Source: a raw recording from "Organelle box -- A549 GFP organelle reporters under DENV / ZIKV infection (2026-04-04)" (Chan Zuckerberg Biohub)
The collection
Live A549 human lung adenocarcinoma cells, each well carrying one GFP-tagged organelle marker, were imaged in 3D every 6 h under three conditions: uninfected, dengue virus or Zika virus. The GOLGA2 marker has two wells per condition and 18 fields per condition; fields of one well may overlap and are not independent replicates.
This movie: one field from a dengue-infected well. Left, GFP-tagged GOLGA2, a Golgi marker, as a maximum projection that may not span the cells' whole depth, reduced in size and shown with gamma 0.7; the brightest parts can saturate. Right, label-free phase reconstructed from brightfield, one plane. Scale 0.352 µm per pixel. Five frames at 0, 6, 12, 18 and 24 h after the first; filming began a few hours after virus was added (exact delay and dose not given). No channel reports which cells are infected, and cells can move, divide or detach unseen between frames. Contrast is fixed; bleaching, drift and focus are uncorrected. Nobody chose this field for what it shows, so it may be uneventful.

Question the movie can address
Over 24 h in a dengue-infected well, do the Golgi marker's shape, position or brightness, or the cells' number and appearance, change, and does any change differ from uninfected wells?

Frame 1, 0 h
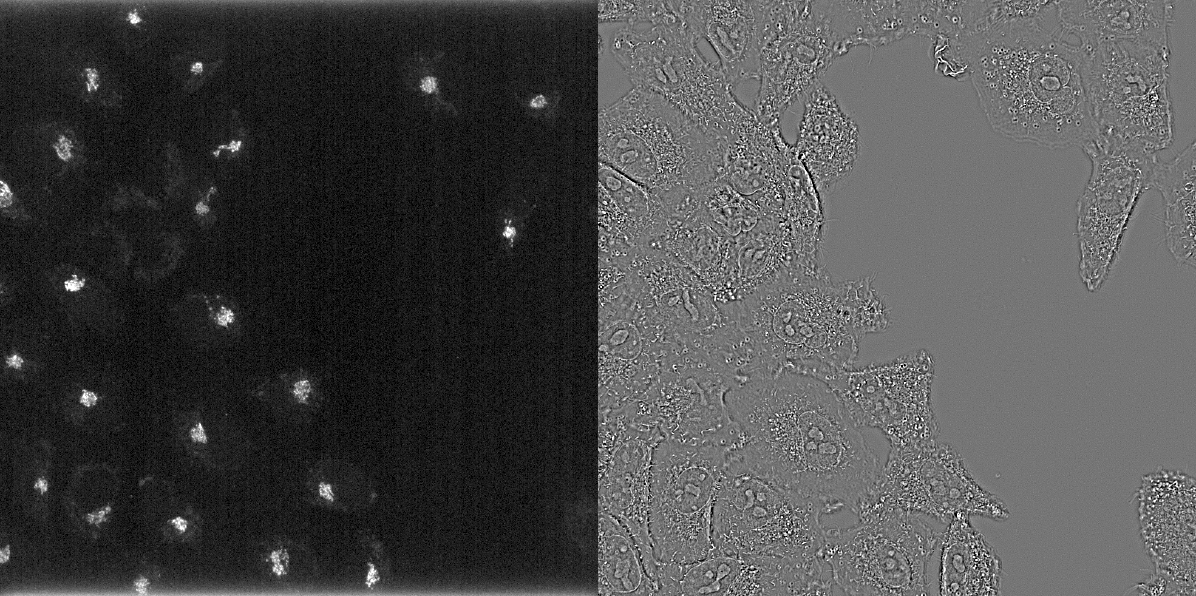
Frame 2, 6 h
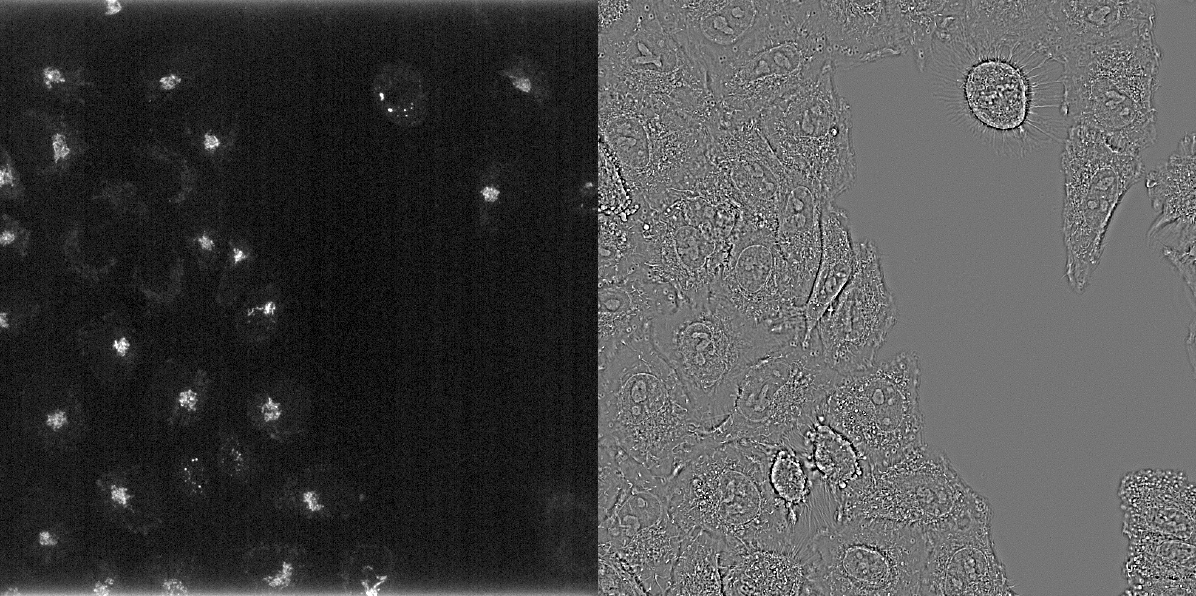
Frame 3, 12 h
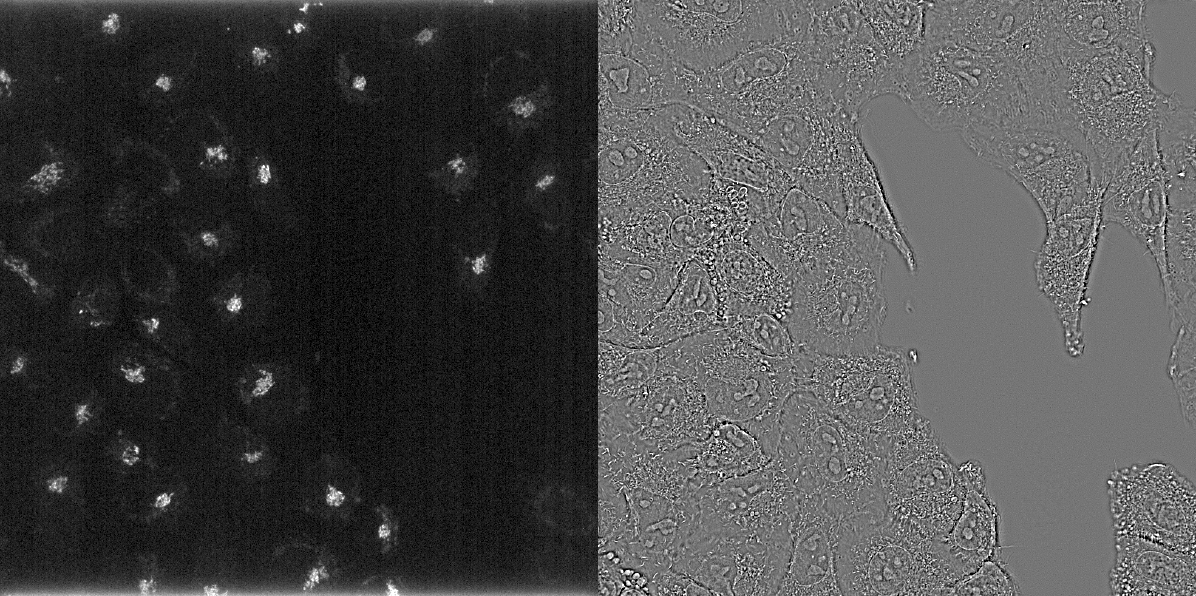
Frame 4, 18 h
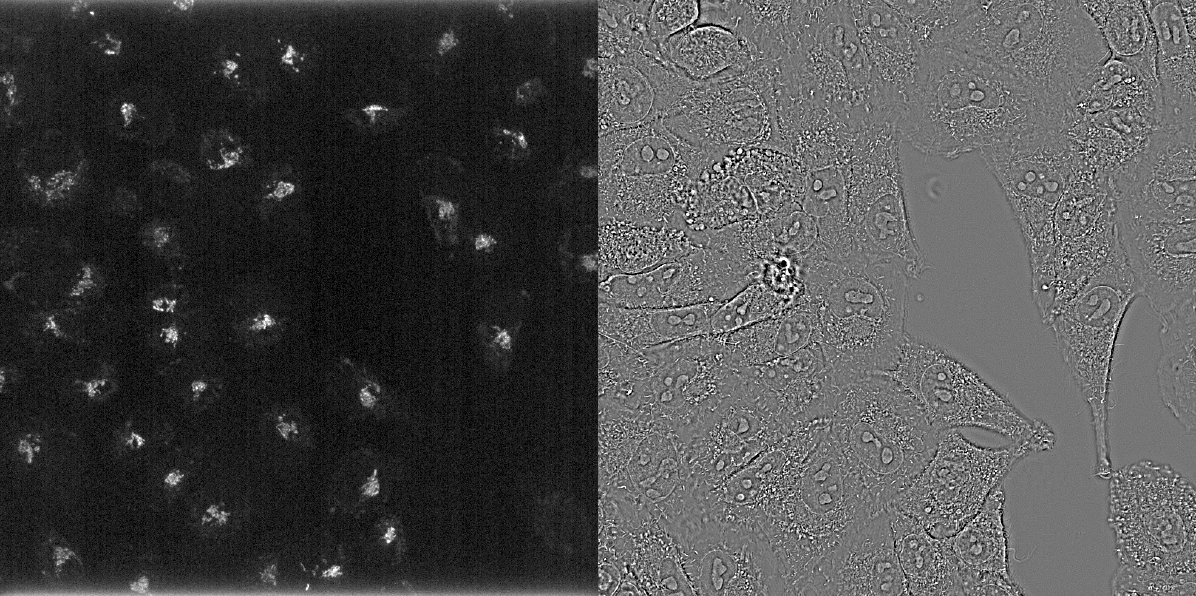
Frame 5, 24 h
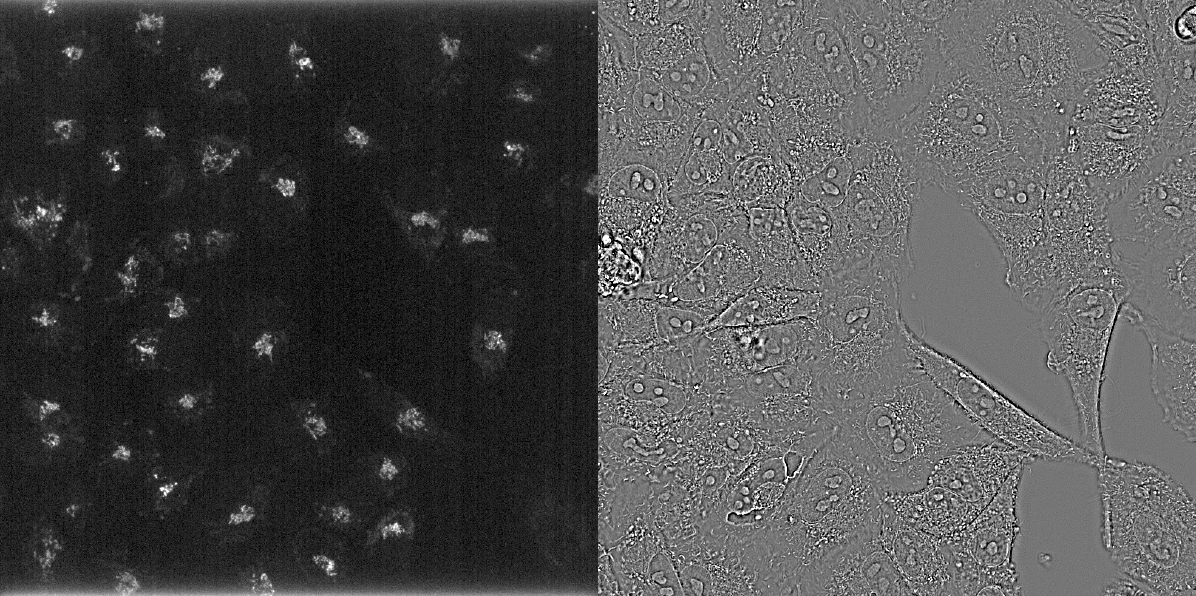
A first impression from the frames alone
GOLGA2 ribbons open into lobes and nets while staying beside the nucleus. Seen: compact knots give way to open, lobed or netlike clusters in about half of labelled cells at 18 h, and this persists at 24 h without general dispersal. Earlier notes measured median compactness falling from 0.82 to 0.70-0.72, with two other dengue fields shifting and three uninfected fields staying compact. Known: dengue can spread GM130 in other lines. Inference: the ribbon loses lateral packing while its centrosomal anchoring is kept, which suggests stress or altered cargo load more than microtubule loss. The late, shared onset could mean a secreted factor such as NS1 acts on uninfected neighbours too.

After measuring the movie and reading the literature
Golgi loosens in dengue- and Zika-exposed lung cells
In one dengue-infected field, Golgi clusters less compact than usual rose from 4 of 17 at the start to 29 of 37 at 24 hours, mostly as a moderate loosening beside the nucleus; fields from one other dengue well and two Zika wells changed the same way and fields from two uninfected wells did not, but which cells were infected is unknown.

What limits the claim comes first. No channel marks infected cells, each condition has two wells, and I used one field per well. Counting only very open Golgis (below the uninfected 10th percentile), dengue does not differ from uninfected: 7/37 and 7/27 at 24 h against 7/73 (p 0.23 and 0.051); Zika does, 12/29 and 15/36. Adjusting for brightness, sharpness and size leaves a main-field effect of -0.05±0.06, though sharpness is partly the phenotype itself; Zika keeps -0.13 to -0.15. Brightness matching gives p 0.04 in the main field and 0.15 in the second dengue field.

What is seen is a broad, moderate loosening. The normally tight Golgi knots in the main field fall in median compactness from 0.90 to 0.71 at 18 h and 0.68 at 24 h; the other dengue field reaches 0.61, the two Zika fields 0.56 and 0.52, and the two uninfected fields remain at 0.88 and 0.91. Golgis below the uninfected 20th percentile number 19/28 at 18 h and 29/37 at 24 h in the main field, against 11/71 and 15/73 in uninfected fields. The first reader's 'about half' is fair for this cutoff, but there is no shift yet at frame 3 of this field (6/23). With the well as unit, four of four infected fields fall more than two of two uninfected, which can reach only p 1/15.

Dengue Golgis do not scatter: the median Golgi is one piece and radius of gyration rises only from 1.97 to 2.26 µm. They appear next to nuclei by eye. 'Netlike' is a visual impression; hole counts did not support it. Individual cells were not followed.

The projection, 8-bit scaling and focus could contribute: a maximum projection flattens a 3D ribbon, and bright early knots can clip. Clipping every frame, blurring, changing threshold and dimming all keep the infected/uninfected difference, so these alone are unlikely to produce it. Changes in cell height need the raw 3D data.

Flavivirus remodelling of the cis-Golgi is the best explanation, by inference. The nearest opened paper, PMC8648732, already shows dengue and Zika expanding GM130 in other lines, with NS1 expressed in cells sufficient. PMC8699624 shows a Zika-loosened Golgi kept around a central viroplasm, one possible reason for opening without leaving the centre. Microtubules, anchoring, cargo load and secreted NS1 acting on neighbours are all untested here.

The record has no paper. What remains new is a timed live A549 example of a known effect, stronger for Zika than dengue in these fields.

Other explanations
1. Secreted factor (NS1, interferon) on uninfected neighbours: about 15% as main cause. Untested. The shift is broad (29/37 below the 20th percentile at 24 h), but a high dose predicts the same. No spatial clustering (B5 -0.01 at 18 and 24 h), uninformative at these numbers and without a positive control.
2. Well or inoculum effect (medium, virus-stock supernatant, plate position): about 15%. Two well sets agree and the change is delayed; no mock-inoculum detail in the record.
3. Focus, projection, saturation or brightness: about 10% for the whole dengue shift, less for Zika; it may well contribute to dengue's size. Against my reading: fine-to-coarse energy rises in infected fields only (B5 0.51 to 0.69; B1 0.60 to 0.58, B4 0.51 to 0.56), and adjusting for it halves the dengue effect. For my reading: 1.5 px blur keeps the difference (B5 0.94 to 0.82; uninfected 0.95 to 0.93 and 0.96 to 0.95).
4. Change of cell height or spreading altering the 2D projection: not testable here; density alone does not do it (uninfected B4 reached 42 and 39 Golgis and stayed compact).
5. Mitosis or dying cells: under 5%. Scattered puncta occur in uninfected fields too; most loose Golgis in the main field lie in flat adherent cells, some beside debris (a check crops, by eye).

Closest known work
Nearest opened: PMC8648732 (passages): dengue and Zika expand/disperse GM130 in BHK-21, Vero E6 and mosquito cells, fixed at 48 h, with TFE3 activation; NS1 expressed in cells suffices, NS3 does not. Same viruses, marker and direction. Differs: cell lines, fixed, diffuse cytoplasmic signal rather than a juxtanuclear loosening; no test on neighbours in the passages read.
PMC8699624 (opened, passages): Zika in SNB19 cells at 24 h, GM130 goes from a contiguous unit to a more dispersed structure at the core and surface of the viroplasm, with the centrosome. Same: loosened Golgi kept centrally. Differs: Zika only, other line, fixed.
Abstract only: PMC7925091 (hepatitis C fragments the Golgi via IRGM); PMC8435300 (Golgi barely visible in Zika-infected glioblastoma cells); PMC11627363 (avian influenza fragments the Golgi in A549).
Left as new: only the live A549 setting, the 6 h timing and the side-by-side dengue/Zika degree, in one field per well.

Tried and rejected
Hole counts did not separate conditions, so 'netlike' is not quantified. Spatial clustering: none found, few cells, no positive control. Strict 10th-percentile cutoff: negative for both dengue fields, positive for both Zika fields. Brightness matching: dengue B2 not significant (p 0.15); covariate adjustment leaves B5 at -0.05±0.06; my earlier wording that the dengue change simply survived brightness matching was too strong. Cells were not tracked across 6 h gaps, so conversion of individual ribbons is not shown. Two folders (other3, other9) were on disk but I had not opened those movies and did not use them.

